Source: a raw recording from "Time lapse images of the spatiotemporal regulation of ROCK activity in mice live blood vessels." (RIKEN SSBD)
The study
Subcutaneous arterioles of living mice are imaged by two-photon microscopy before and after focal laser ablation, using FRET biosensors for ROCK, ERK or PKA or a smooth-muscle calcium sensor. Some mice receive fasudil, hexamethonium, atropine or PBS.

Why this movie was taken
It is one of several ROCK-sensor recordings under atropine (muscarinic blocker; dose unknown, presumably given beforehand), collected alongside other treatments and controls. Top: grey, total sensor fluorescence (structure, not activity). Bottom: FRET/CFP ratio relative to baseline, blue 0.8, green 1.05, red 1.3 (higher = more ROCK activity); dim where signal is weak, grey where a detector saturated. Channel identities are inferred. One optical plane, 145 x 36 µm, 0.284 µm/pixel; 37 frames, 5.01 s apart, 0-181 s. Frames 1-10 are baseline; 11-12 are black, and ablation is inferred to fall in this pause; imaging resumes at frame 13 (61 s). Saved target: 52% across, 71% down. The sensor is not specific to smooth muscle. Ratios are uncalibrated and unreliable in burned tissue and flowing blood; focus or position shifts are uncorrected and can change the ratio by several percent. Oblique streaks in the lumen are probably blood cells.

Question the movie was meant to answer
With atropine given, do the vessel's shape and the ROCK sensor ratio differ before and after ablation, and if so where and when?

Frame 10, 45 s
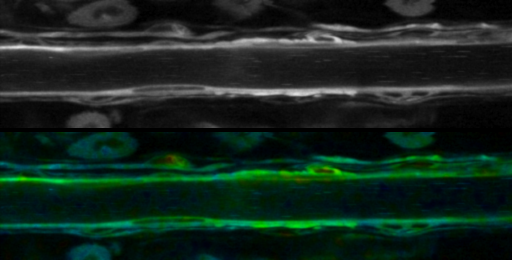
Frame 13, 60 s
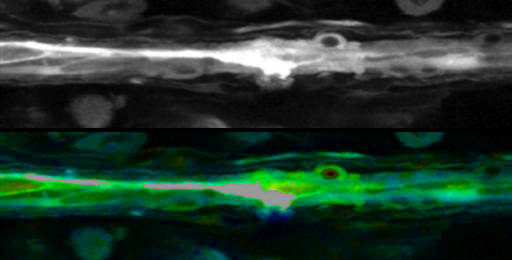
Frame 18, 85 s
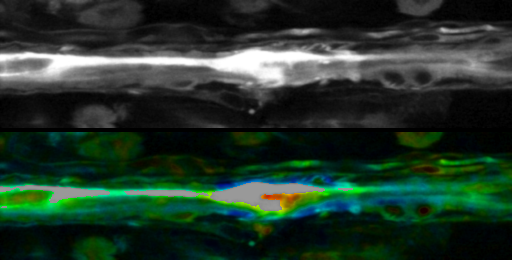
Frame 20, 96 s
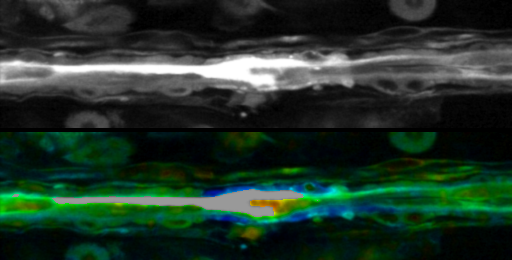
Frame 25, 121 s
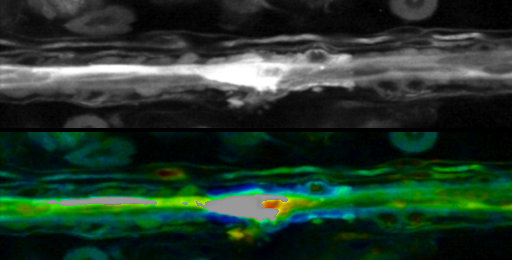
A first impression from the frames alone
Bodies outside the vessel show a synchronous, reversible ratio rise that ends while the arteriole is still closed. Seen: the outside bodies are near baseline at 60 s, clearly higher by about 70-80 s, and back to baseline by about 106 s. This happens together on both sides of the vessel and at steady brightness. Seen and unexplained: the body below the vessel is also displaced toward it from 60 s and moves back to the field edge at about the time the ratio recovers. The onset of displacement precedes the ratio rise, but the recoveries roughly coincide. Inference: candidates are a ROCK response to tissue strain, a diffusible injury signal, transient pH or oxygen change after flow stops, or an optical change. Recovery while the vessel is still closed argues against lost flow being a sufficient sustained cause.

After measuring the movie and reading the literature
Cells beside an injured arteriole briefly signal together
After a laser burn on a small artery in a living mouse, all four cell-like bodies tracked outside it showed an 11-15% rise in a Rho-kinase sensor's signal that faded in under a minute while the artery was still closed; what causes the rise is untested.

First, what is missing: no dead sensor, fasudil, pH or calcium measurement, z-stack or unburned movie could be tested, so the cause is unproven.

What is seen is solid. In the main movie 4 of 4 rounded bodies beside the arteriole sit near 0.95 before the burn and at the first frame afterwards, climb 11-15%, and are back within noise by 95-110 s. Peaks are 8 to 13 baseline standard deviations. The left lumen stays closed until 176 s, so the signal ends before flow could return through it.

Focus was the main worry, because the plane shifts after ablation. It does not explain the rise: body D keeps nearly the same image from frame 13 to 17 (correlation 0.94-1.00 with frame 16) while its ratio goes from 0.963 to 1.075. Its fall does coincide with a plane change. Bodies B and C keep nearly steady brightness; A and D do not, partly through changing masks. Scattered light does not fill the dark tissue near A and B.

The proposed link to movement does not hold. Three bodies hardly move yet respond, and in movie 10e a body is nearly back in place while its ratio is still 1.18. Onset is near-synchronous, recovery is not; the body nearest the burn lasts longest, a single case.

Over six movies, 9 of 12 measured bodies rose by about 10% or more; six of the nine returned to about their starting level. In 10e a body goes from 1.01 to 1.18 and returns. In hexamethonium movie 8f a bright body rises from 0.94 to 1.12 at constant brightness but ends at 1.04. In 7c and 11f the rise is sustained, so prompt recovery is not universal. The opened control movie changed field and could not test it. The pooled wall ratio does not follow the outside ratio, although it is slightly raised in 7c and 8f.

The best reading, inferred, is an injury signal such as ATP and calcium acting on neighbouring cells and activating ROCK. Calcium activates ROCK in fibroblasts, though more slowly; laser injury evokes calcium transients of about 25 s in microglia, the nearest known result. A pH effect or another kinase remains open, and cell identity is unknown. No source-paper text was available, and searches found no report of this extravascular ROCK-sensor transient.

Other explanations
1. pH, ionic or metabolic effect on the acceptor, about 25%. For: seconds-scale, reversible, shared by many bodies. Against: a rise needs alkalinisation, whereas stopped flow usually acidifies (established knowledge); near-steady total brightness in B, C and the 8f bright body leans toward reciprocal donor/acceptor change, but channel weights are unknown. Not excluded.
2. Other kinase crosstalk on the sensor (for example PKA), about 15%. Not testable here.
3. Focus or position as main cause, about 8%. For: plane shifts during frames 13-20, and D's recovery coincides with the plane returning. Against: D at frames 13-17; 8f bright body.
4. Tissue strain, about 4%. Against: A-C barely move; in 10e the body is nearly back by frame 23 (y 114 of 116) while its ratio is 1.18. One body in one movie shows this dissociation.
5. Lost flow. May contribute, but main recovers while closed, and in 7c the rise persists after the left lumen reopens at frame 21.
6. Scatter from the burn, about 3%. It outlasts the transient and background near A/B is flat; near D it is not flat.

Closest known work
Nearest opened: PMC4424843 (passages). Focal two-photon laser injury in mouse cortex evokes microglial calcium transients of 25.0-26.9 s, mostly purinergic, occasionally simultaneous in several cells. Same: laser injury and similar duration. Differs: calcium not ROCK, brain, and some transients come many minutes later. Left as new: a ROCK-sensor rise within seconds in connective-tissue bodies beside an arteriole.
PMC11548655 (opened, passages): ionomycin activates RhoA and ROCK sensors in fibroblasts via CaM/CaMKII. Differs: culture, no injury, continuous rise over minutes.
PMC13738708 (opened, abstract only available): ATP-dependent endothelial calcium wave after laser injury, stopping about 197 um away. Differs: endothelium, calcium.
PMC13206805 (not opened, abstract): macrophage calcium transients after wounding in zebrafish.
PMC7383902 (opened, passages): review of intravital FRET; the retrieved passages show no such result.

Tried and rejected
Displacement as cause: rejected. Pure focus artefact: rejected for the rise, not for D's fall. Scatter or saturation: rejected.
Timing by distance: onsets lie within about one 5 s frame, so no wave speed; B's longer duration is one body.
Could processing have made it? There is no projection: one plane per frame. Values are medians over threshold masks of a smoothed, colour-coded, compressed movie, so mask changes could add a few percent but not a delayed rise in four separate bodies. Baseline scaling is fixed per movie. The 45-60 s gap hides the first seconds, so true onset relative to the burn is unknown. Bodies were chosen because visible, not at random.
Measurements against the reading: 10e upper right falls (1.08 to about 1.03, but the mask changes); Fig2E spot is flat; 11f lower right rises weakly; 7c and 11f do not promptly recover; the 8f bright body recovers partly; pooled 10e stays high; wall ratio is up by 0.01-0.03 in 7c and 8f, so the wall does not generally fall; the 10e body rises again at frames 38-40 (1.04 to 1.12), unexplained.
Unreliable tracking: D in baseline and late frames, 11f after frame 29, 7c and the 8f upper cell before the burn.

